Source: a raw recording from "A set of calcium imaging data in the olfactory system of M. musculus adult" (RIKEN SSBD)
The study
Two-photon GCaMP imaging of olfactory sensory neurons and mitral/tufted cells in living adult mice under controlled nasal airflow and odor. Across series, airflow rate, odor, dilution, and periodic or continuous airflow are varied.

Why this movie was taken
It is one trial of a concentration series, which the file name labels mouse 2, with valeraldehyde and benzaldehyde. Here the odor is benzaldehyde 1:2700 (inferred from a file label). The mouse is tracheotomized, with artificial sniffing at one cycle per 0.6 s (inferred). GCaMP3 reports calcium in olfactory bulb mitral/tufted cells, inferred to be dendrites in glomeruli. Both panels show the same 509 x 24 µm strip, 0.66 µm per pixel before 3x enlargement. Top: fluorescence in gray. Bottom: dF/F against the 48-53 s mean: black no change, red +30%, yellow +80%, white +150% or more, blue -25%, cyan -50%. The 207 frames, 0.106 s apart, each average 3 scans and cover 48.0-69.8 s of a 73 s recording. Odor timing was not recorded; onset near 55 s is inferred from sampled trials of the series. Blurring limits fine detail, strong changes may clip, and motion and bleaching are uncorrected.

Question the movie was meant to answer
Does fluorescence along the strip change around odor presentation, and if so where, when, in which direction, and with any relation to the sniff cycle?

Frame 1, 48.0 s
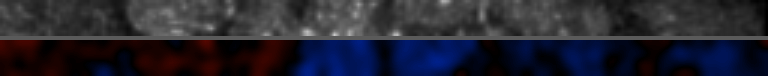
The strip crosses a row of probable glomeruli on the olfactory bulb, seen in the grey GCaMP3 image as rounded, mottled territories tens of micrometres wide with dimmer gaps between them. In each glomerulus, axons of sensory neurons sharing one odorant receptor release glutamate onto the apical dendrites of mitral and tufted cells, while periglomerular and short-axon cells restrain both sides. GCaMP3 in the mitral/tufted dendrites brightens as calcium enters during depolarization and spiking. In other work, airflow alone can drive this circuit, because many sensory neurons also respond to mechanical force, so glomeruli can follow sniffing without odor. Here the tracheotomy separates nasal airflow from breathing, and the trial asks how benzaldehyde alters activity under an imposed 0.6 s sniff.

Odor is presumably still absent, yet the dendrites are not uniformly at rest. Calcium signal sits modestly above its pre-odor mean in territories toward one end and below it in several toward the other, with two lowered territories separated by a nearly unchanged gap. Such glomerulus-sized patches suggest that glomeruli are at different points of ongoing, perhaps sniff-locked, activity. A single frame cannot establish that rhythm, and slow drift or slight tissue movement could contribute.

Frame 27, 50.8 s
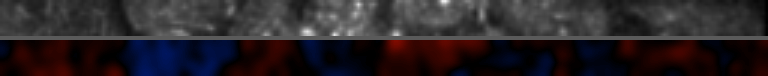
Before the presumed odor, mitral/tufted dendrites are rhythmically active at the imposed sniff rate, and different glomeruli peak at different points of the cycle. In the central territory, GCaMP3 signal climbs to about +5 to +9% and sinks to about -6 to -10% in every cycle from 48.0 to 50.8 s, with a period of 0.60 s. The bright, punctate glomerulus swings as strongly and slightly earlier. The large rounded one peaks about 0.2 s, a third of a cycle, before the central one, while the end territory runs nearly opposite to the punctate one. The smaller territory between the rounded and punctate ones shows no clear rhythm, and the far-end territory follows the sniff only weakly.

Airflow probably drives mechanosensitive sensory axons, with input latency, input strength and local inhibition setting each glomerulus's timing and depth. Such regular reversals make the slow drift I raised earlier an unlikely main cause. Territory borders stay put and neighbours peak at different times, so shared tissue movement is also a weaker explanation.

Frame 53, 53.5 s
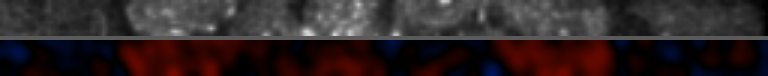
The mitral/tufted dendrites continue their probable airflow-driven rhythm, with no sustained odor-like change yet. The central glomerulus peaks at 51.3, 51.8, 52.4 and 53.1 s, at about +8 to +12%, and falls below its mean between them, nearing its mean again at 53.5 s. The rounded glomerulus keeps its lead, peaking at 51.1, 51.7, 52.2, 52.9 and 53.5 s.

Placed on the 0.6 s sniff, these values suggest a stable relay: calcium rises first in the rounded glomerulus, about 0.1 s later in the far-side one, 0.14 s later in the punctate one and 0.2 s later in the central one. The end territory peaks when the far-side and punctate ones are lowest, at 52.1 and 52.7 s for example. Different latencies of sensory input and different local inhibition probably set this order. In other work, tufted cells in anesthetized mice spike earlier in the odorless sniff than mitral cells, near 150 against 270 ms after inhalation onset (PMC7378796), so the mix of cells in each glomerulus could also matter. GCaMP3's slow decay would blunt each cycle, so the underlying spiking is probably sharper.

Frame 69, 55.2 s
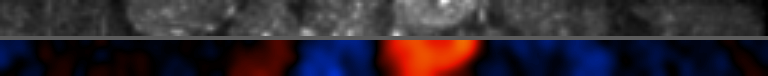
Mitral/tufted dendrites in the central glomerulus begin what is probably the benzaldehyde response. Until 55.1 s this glomerulus still follows the sniff, with ordinary peaks near +10% at 53.6, 54.2 and 54.9 s and a return to its mean at 55.1 s. GCaMP3 signal then jumps within one 0.1 s frame to about +35% at 55.2 s, a phase where the 0.6 s rhythm predicted a trough, and the glomerulus brightens while its borders stay in place. Its sensory axons probably carry a benzaldehyde-sensitive receptor and add strong glutamate drive to the airflow input. The jump fits the inferred onset near 55 s, but whether it lasts is not yet known.

The neighbours do not share it. The punctate glomerulus skips its sniff peak at 54.8 s, where every earlier cycle gave +4 to +12%, and falls to about -12% at 55.1 s; the rounded one misses its expected rise near 55.2 s. The far-side territory, at -6%, is little lower than in an ordinary sniff trough. Short-axon and periglomerular cells could be spreading inhibition, but the punctate lapse starts before the central jump, so weaker sensory input in that one cycle is also possible.

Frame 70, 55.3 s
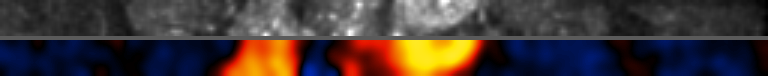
Benzaldehyde drive now probably reaches a second glomerulus, the smaller one between the rounded and punctate territories. Its mitral/tufted dendrites rise from about +7% at 55.2 s to roughly +55% one frame later, while the central glomerulus climbs to about +75%. Bright puncta in the second glomerulus intensify without moving, which argues for calcium entry rather than tissue shift. The jump far exceeds the earlier sniff swings. Its lag of about 0.1 s, within the same sniff, could reflect a less sensitive receptor, slower sensory input or stronger feedforward inhibition.

The punctate territory splits. The half facing the central glomerulus rises to about +20%, while the half beside the second glomerulus stays near -5%. Blur may carry some of the central signal across, but the punctate dendrites also brighten in place. Both halves had shared one sniff rhythm, so they may be two abutting glomeruli with different receptors, or parts of one under different inhibition. The low in the half beside the second glomerulus therefore continues, so spreading inhibition remains possible there. The rounded and far-side territories also remain slightly low, so the response is selective.

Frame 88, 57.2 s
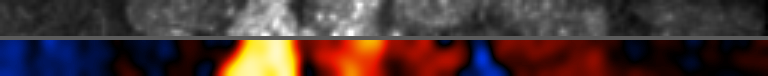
Benzaldehyde drive now separates the two most strongly responding glomeruli. Mitral/tufted dendrites in the second glomerulus overtake the central ones by 55.4 s, reach about +140% at 56.0 s and are still near +115% at 57.2 s, dipping with each sniff to as low as +70% at 57.0 s. The central glomerulus peaks near +105% at 55.7 s, then falls from about +80% at 56.3 s to roughly +15%. Because its neighbour stays high, simple odor removal is an unlikely explanation. Sensory adaptation or growing local inhibition probably curtails its firing, with GCaMP3's decay smoothing the fall.

Weaker responses differ in sign. The rounded glomerulus is briefly excited, with sniff peaks of +16% at 55.7 s and +26% at 56.3 s, above its pre-odor +11% at most, before easing. The central-facing half of the punctate territory swings between +15 and +45%, but the half beside the second glomerulus stays near or below its mean until 57.0 s. The end territory sinks to about -10% by 55.9 s, and a narrow wedge beside the central glomerulus to -15%, while tissue borders hold still. Lateral inhibition is likely: in other work, odor suppression of mitral/tufted dendrites survives block of presynaptic GABA-B inhibition but is lost when glutamate receptors in the bulb are blocked (PMC8578712).

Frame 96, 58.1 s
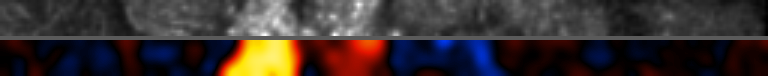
Mitral/tufted dendrites in the central glomerulus lose their benzaldehyde response and drop below their pre-odor level, while the second glomerulus stays strongly driven. Central GCaMP3 signal sinks from about +15% at 57.2 s through zero near 57.7 s to roughly -5% at 57.9-58.1 s, and the sniff peak predicted at 57.9 s is absent. A fading odor response alone would return it only to baseline, so local inhibition may now outweigh excitation. Alternatively, its sensory axons may have adapted enough to lose their airflow response as well. The undershoot is still small and recent.

The second glomerulus continues to follow the sniff: its signal dips to about +88% at 57.5 s, recovers to roughly +120% at 57.8 s and dips again by 58.1 s. The punctate and far-side glomeruli rise with it, and even the punctate half beside the second glomerulus, low until 57.0 s, reaches +20%. Airflow therefore still reaches the bulb and the central loss is local; odor probably persists too. The rounded glomerulus meanwhile ends its brief excitation, with one last +7% peak at 57.5 s before slipping below its mean, and the end territory stays below its own.

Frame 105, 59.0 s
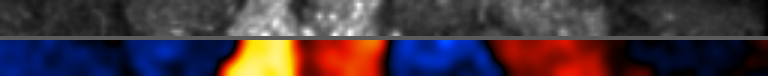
The central glomerulus settles into a sustained low state while neighbouring glomeruli keep following the sniff. Its mitral/tufted dendrites sink from about -5% at 58.1 s to roughly -15% by 59.0 s, with no rise near 58.5 s, where the pre-odor rhythm predicted one. The undershoot now outlasts a full 0.6 s cycle, so it is more than a sniff trough. Continuing inhibition after strong excitation could hold these cells down. Adapted sensory axons that no longer relay airflow could also do so; calcium in the dendrites cannot separate the two.

Benzaldehyde drive probably persists in the second glomerulus, which peaks near +109% at 58.5 s, falls to about +69% at 58.8 s and recovers by 59.0 s. The punctate and far-side glomeruli peak with it, the far-side one reaching about +20%. The end territory stays below its mean throughout, and the rounded one sinks to -10%. The rounded glomerulus's swing is about half its pre-odor size and its small peaks come earlier in the sniff, so it falls as the second glomerulus and punctate ones rise. Lateral inhibition cutting its rise short could explain this, although its excitation followed by a low also resembles the central sequence in miniature.

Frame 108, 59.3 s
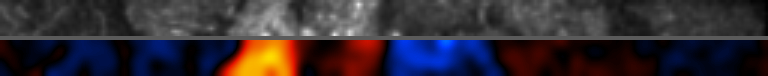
Mitral/tufted dendrites in several glomeruli enter the falling phase of the sniff together, and the benzaldehyde drive in the second glomerulus may be weakening. There, GCaMP3 signal falls from about +99% at 59.0 s to roughly +59%, below the +69% of the 58.8 s trough. Fading odor, adapting sensory axons or accumulating inhibition could deepen the trough, but one cycle cannot distinguish them, and the next peak will be more telling.

Both halves of the punctate territory lose much of their rise over the same 0.3 s. The half beside the second glomerulus falls from about +19% to +3% and the half facing the central one from +39% to +16%, so the second half keeps its extra, probably odor-driven, excitation through the trough. The far-side glomerulus falls earliest, to about +4%, while the end and rounded territories recover partly toward their means, preserving the opposite timing.

The central glomerulus stays near -15%, missing another rise predicted near 59.1 s. Its loss of sniff-driven activity therefore persists, consistent with either inhibition or sensory adaptation.

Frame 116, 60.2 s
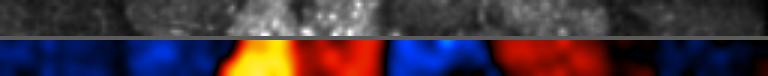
Mitral/tufted dendrites in the second glomerulus are gradually losing their benzaldehyde drive while still following each sniff. Their GCaMP3 signal peaks near +89% at 59.6 s, below the earlier +109% and +99%, dips to about +50% at 60.0 s, deeper than the +59% at 59.3 s, and is back near +80% at 60.2 s. Falling peaks and troughs suggest partial sensory adaptation or slowly accumulating inhibition.

The central-facing half of the punctate territory declines in parallel: its sniff peaks drop from about +39% at 59.0 s to +33% at 59.6 s and +30% at 60.2 s. The half beside the second glomerulus instead holds near +20%, so the odor-driven difference between the halves is closing. Airflow drive to the far-side glomerulus holds up, reaching about +17% and then +20%, slightly ahead of the punctate peaks.

The rounded glomerulus did not complete the recovery I described at 59.3 s: it stays near -10%, while the end territory rises only to its mean, in antiphase. The central glomerulus remains suppressed near -18%, so its neighbours' intact rhythm again points to local causes.

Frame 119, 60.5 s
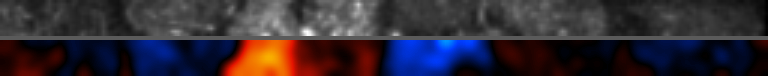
Mitral/tufted dendrites in the second glomerulus fall into another deep sniff trough as their benzaldehyde drive keeps weakening. GCaMP3 signal reaches about +84% at 60.3 s, below the previous +89% peak, then drops to about +50% at 60.5 s, matching the trough at 60.0 s. The 0.6 s spacing is intact, so each sniff probably still delivers odor, but sensory adaptation, accumulating inhibition or declining odor now leaves less excitation.

The far-side glomerulus leads this falling phase, already fading at 60.3 s, while the punctate one holds until then and drops to about +8-10% by 60.5 s. Its two halves end nearly equal, because the one facing the central glomerulus loses the lead it had kept through earlier odor sniffs. Since the far-side glomerulus also rose first, its whole cycle is shifted earlier, which suggests earlier airflow input rather than only faster local inhibition.

The end territory climbs from about -8% to its mean, in antiphase, and the rounded glomerulus recovers only from -13% to -7%. The central glomerulus stays near -18%, with no sign of release.

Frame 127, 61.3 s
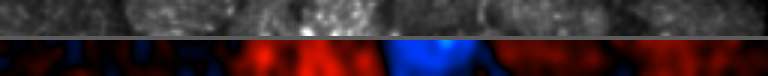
Mitral/tufted dendrites in the second glomerulus abruptly lose most of their benzaldehyde drive while the sniff continues. Their GCaMP3 signal still peaks near +77% at 60.8 s, then falls to about +25% at 61.2 s and +15% at 61.3 s, although the punctate glomerulus, which had peaked with it, is already rebounding. The earlier gradual decline suggested adaptation or inhibition; this steeper loss makes the end of odor delivery more likely, about 6 s after onset, with airflow still driving the bulb.

Several low territories change at once, as odor offset would predict. The far-end territory, quiet and slightly below its mean at 61.2 s, jumps to about +11% in one frame. The rounded glomerulus climbs from -14% at 60.9 s to its mean. Both could be escaping odor-driven inhibition, although the far-end jump is so far a single frame. The central glomerulus stays near -20%, so its suppression has not lifted.

Within the punctate territory, the half beside the second glomerulus now rises to about +25%, more than the +15% of the half facing the central one. The first may be losing inhibition while the second loses odor drive.

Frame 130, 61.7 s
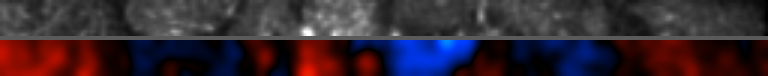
Benzaldehyde drive in the second glomerulus has probably ended, leaving its mitral/tufted dendrites without a sniff rebound. GCaMP3 signal there declines from about +17% to +4% or less by 61.7 s, with no new peak while the punctate glomerulus reaches roughly +23% at 61.4 s. Airflow therefore still drives the bulb, supporting odor offset, although residual inhibition could also blunt this glomerulus's response.

Territories held low during odor now rebound. The end territory climbs to about +15% between 61.4 and 61.7 s, twice its highest pre-odor sniff peak, and the wedge beside the central glomerulus crosses from below its mean to about +7%. The far-end rise lasts several frames before easing, so it was not a one-frame fluctuation. The rounded glomerulus is back near its mean, with a trough of only about -4% where it had reached -14%. Together these changes fit release from odor-driven inhibition. The far-side glomerulus instead falls slightly below its mean, so the release is selective.

The punctate half beside the second glomerulus peaks near +32% and stays at +19% as the half facing the central one falls to +4%, reversing their balance during odor. The central glomerulus stays near -18%, so its suppression outlasts the drive next door.

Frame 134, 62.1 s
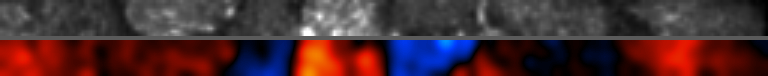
Mitral/tufted dendrites in the second glomerulus now drop below their pre-odor level, as the central ones did after their own response. Their GCaMP3 signal falls from about +4% to roughly -8% by 62.1 s, with no rise as the punctate glomerulus peaks. Fading drive alone would stop at baseline, so lingering inhibition or adapted sensory axons probably hold them down, now in both strongly driven glomeruli.

Neighbours swing harder. The punctate half beside the second glomerulus, suppressed early in the odor, climbs from about +13% at 61.8 s to +45%, above its +32% peak one sniff earlier; the other half reaches only +20%. The far-end territory averages about +23% at 62.0 s, more at its core, and the end territory stays raised near +15%. The rounded glomerulus rises to +15% at 61.9-62.0 s and already eases as the punctate one peaks, recovering its pre-odor lead. These rises support release from odor-driven inhibition, although stronger airflow input remains possible. The far-side glomerulus barely exceeds its mean, so any release is selective, and the central one stays near -17%.

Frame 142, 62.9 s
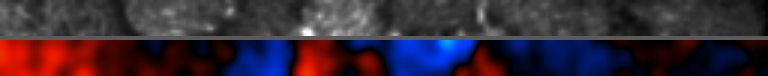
With benzaldehyde probably gone, the less-driven glomeruli return to their airflow relay, while both strongly driven ones stay suppressed. The rounded glomerulus peaks near +15% at 62.4 s and the punctate one near +34% at 62.6 s, with +47% in its half beside the second glomerulus. The end territory, raised throughout, is highest near 62.3 and 62.8 s, when the punctate one is falling. The rounded glomerulus's recovered lead over the punctate one thus repeats, supporting stable differences in input latency and local inhibition. The end territory's swing is no larger than before odor; its whole level has moved up to about +15-20%, as has the wedge beside the central glomerulus.

In the second glomerulus, mitral/tufted dendrites settle near -12% without a clear sniff peak, and the central ones stay near -18%. Their shared silence beside a strong rhythm favours a local after-effect, either inhibition or sensory adaptation.

The far-end surge decays from about +18% to its mean, with only a small bump at 62.6-62.7 s, so the strongest release there was brief. The far-side glomerulus peaks only at its mean near 62.5 s and sinks to -7%, against +16-20% peaks during odor; odor may have boosted it weakly.

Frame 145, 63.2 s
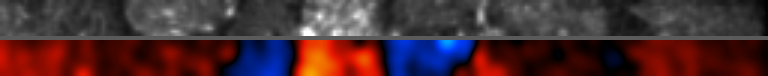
Another sniff recruits the airflow relay while both strongly benzaldehyde-driven glomeruli stay silent. As the end territory eases from about +20% to +15%, mitral/tufted dendrites in the rounded glomerulus rise to roughly +12% by 63.1 s and begin to fade. The punctate ones keep climbing to about +34% at 63.2 s, one 0.6 s cycle after their last peak. Their calcium rises most beside the second glomerulus, to about +47%, and less, to about +25%, in the half facing the central one, with the dendrites between rising least. Input or inhibition therefore probably differs within this territory, or it holds two glomeruli.

The far-side glomerulus recovers from about -7% to slightly above its mean, so its low at 62.9 s was at least partly a sniff trough. The far-end territory reaches +12%, also one cycle after its last bump, which suggests it now follows airflow too.

The second glomerulus holds near -12% and the central one near -15 to -18%. Airflow is reaching their neighbours on both sides, so adapted sensory input or lingering inhibition specific to these two remains the likelier cause.

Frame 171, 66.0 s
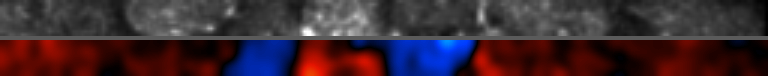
Mitral/tufted dendrites in the far-side glomerulus regain a strong airflow response, while both strongly benzaldehyde-driven glomeruli remain suppressed. Far-side sniff peaks climb cycle by cycle from about +5% at 63.2 s through +9% at 64.4 s to +15% at 64.9 s and +17% at 65.6 s. These peaks equal those during odor, weakening my suggestion at 62.9 s that benzaldehyde boosted this glomerulus. Probably its airflow input recovers after a brief post-odor low, though slow drift could contribute. The far-end territory strengthens alongside it, to about +14% at 65.0 and 65.7 s.

The relay otherwise keeps its timing. The punctate half beside the second glomerulus peaks near +45-50% until 64.4 s and then slightly lower, at about +43%, while the rounded glomerulus holds near +10-14% until its 66.0 s peak drops to +6%.

The second glomerulus holds near -13% and the central one near -18%, now about 4 and 8 s into undershoot. Such persistence slightly favours sensory adaptation over brief synaptic inhibition. In other work, glomerular habituation after a 30 s odor was attributed to the sensory neurons, because direct nerve stimulation still excited the glomeruli (PMC4585128). Sustained inhibition remains possible.

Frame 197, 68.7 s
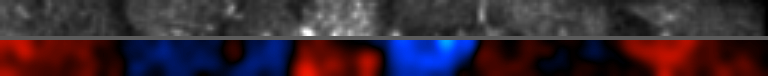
Airflow still drives the bulb's relay, but the enhanced response of the punctate glomerulus is easing, while both strongly benzaldehyde-driven glomeruli stay suppressed. Sniff peaks in its half beside the second glomerulus fall steadily, from about +36% at 66.2 s to +29% at 67.5 s and +24% at 68.6 s. The rounded glomerulus sinks with it, its peaks dropping from about +6% at 66.0 s to near its mean from 67.2 s. Release from odor-driven inhibition may be fading, or sensory input weakening.

The far-side glomerulus peaks near +15-19% until 68.0 s and the far-end one near +15%, neither growing further, so the slow drift I raised at 66.0 s is less likely. Because these two hold up through several sniffs, a general loss of airflow drive also fits poorly. The end territory is high and the rounded one low at both 66.9 and 68.7 s, so their timing holds.

The second glomerulus stays near -12% and the central one near -20%, about 7 and 11 s into undershoot. Neither shows a clear sniff rebound, which fits lasting sensory adaptation or sustained local inhibition.

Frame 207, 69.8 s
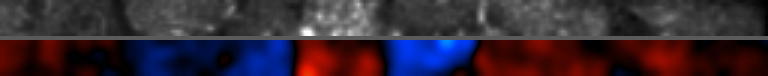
By the end of the recording, the airflow relay still runs sniff by sniff, with its post-odor enhancement largely gone, while the two glomeruli that benzaldehyde drove most remain suppressed. Punctate mitral/tufted dendrites peak near +19% at 69.2 s, fall to their mean by 69.6 s and rebound at 69.8 s, a swing about as large as before odor. The rounded glomerulus keeps its lead, but rises only to about its mean near 69.0 s, against +12% at 63.1 s. The far-side and far-end territories still reach about +15% near 69.2-69.3 s, so the decline is not shared by all. Waning release from inhibition fits this better than weaker airflow or bleaching across the whole strip.

The far-side glomerulus again rises early, by 69.1 s, and the end territory peaks in near-antiphase at 69.4-69.5 s, lower than soon after odor.

The second glomerulus, after a slight lift to about -6% at 69.0 s, is back near -12%, and the central one holds near -19%, roughly 8 and 12 s into undershoot. Benzaldehyde thus leaves a lasting, glomerulus-specific after-effect, from sensory adaptation, sustained inhibition or perhaps reduced mitral/tufted excitability; dendritic calcium alone cannot tell which.

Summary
In each glomerulus, sensory axons sharing one receptor excite mitral/tufted dendrites, while local interneurons restrain both. Before odor (48.0-54.7 s), GCaMP3 signal swings by a few percent up to about 10% with the 0.6 s sniff, in a stable order: rounded, far-side, punctate, then central, spread over 0.2 s, with the end territory opposite to the far-side and punctate ones. Airflow acting on mechanosensitive sensory axons is the probable driver.

At 55.2 s, probable benzaldehyde drive excites the central glomerulus, which peaks near +105% at 55.7 s. The second glomerulus starts about 0.1 s later, reaches roughly +140% at 56.0 s and keeps following each sniff with slowly declining peaks. The central one falls to +15% at 57.2 s and below baseline by 57.9 s, while its neighbour is still strongly driven, so its loss is local. The rounded glomerulus is excited briefly, up to +26%, then suppressed. The end territory and a wedge beside the central glomerulus stay below their means through most of the odor. The punctate territory splits, one half excited and the other held low until 57.0 s.

Near 61.2 s, about 6 s after onset, the second glomerulus loses its drive steeply and several low territories recover together, probably at odor offset. The far-end territory jumps from below its mean to about +20% by 62.0 s, the end territory shifts up by +15-20%, and the formerly low punctate half reaches +45-50% before fading over several seconds. At 69.8 s the central and second glomeruli remain near -19% and -12%; lasting inhibition or sensory adaptation could explain this.

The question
The movie answers most of it. Fluorescence clearly changes around the inferred odor onset, and the change is glomerulus-specific. Strong increases begin in the central glomerulus at 55.2 s and in the second at 55.3 s; decreases begin within the next second in the end territory and the wedge. 57.2 and 60.2 s show the two driven glomeruli diverging; 62.1 s shows the rebound; 62.9 and 69.8 s show both driven glomeruli low. Sniff-locked signal is present before, during and after odor in several glomeruli, with staggered phases. The second carries it strongly only during odor, whereas the central one has it before and loses it. Unrecorded odor timing, unrecorded sniff phase and a single trial leave causation, exact latency and offset unproven. Tissue borders shift by no more than about 0.3 µm, and other glomeruli end above their pre-odor means, so movement and bleaching do not explain the selective changes. A valeraldehyde trial on the same strip also drives the central glomerulus briefly, but then sustains the far-side one instead of the second.

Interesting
1. Central dendrites stop responding while the adjacent glomerulus stays driven, then miss sniff-driven rises for about 12 s. Sensory adaptation or sustained inhibition could silence them. Valeraldehyde leaves similar lows without clear rhythm in the central and far-side glomeruli, so the after-effect follows whichever glomerulus was strongly driven. The local loss is fairly certain, its cause is not. Imaging calcium or glutamate release in the sensory axons, with and without GABA receptor blockers, would separate them.

2. Territories suppressed during odor rebound above their pre-odor level at probable offset: the end territory from about -10% to +20%, the wedge from -15% to +20%, and the punctate half beside the second glomerulus from -10% to nearly +50%. The same three reverse sign in the valeraldehyde trial, which supports release from odor-driven lateral inhibition. Confidence is moderate, since release from reduced sensory input would look alike. Silencing short-axon cells and odor-free controls would test it.

3. Neighbouring glomeruli keep a phase order under airflow, with the rounded one leading the punctate one by about 0.14 s before odor and again afterward, although odor shrinks and shifts the rounded one's swing. Different input latencies could encode airflow timing. Confidence is high for the order and low for the mechanism. Faster imaging with recorded sniff phase, varied airflow rate and separately labelled tufted and mitral cells would help.

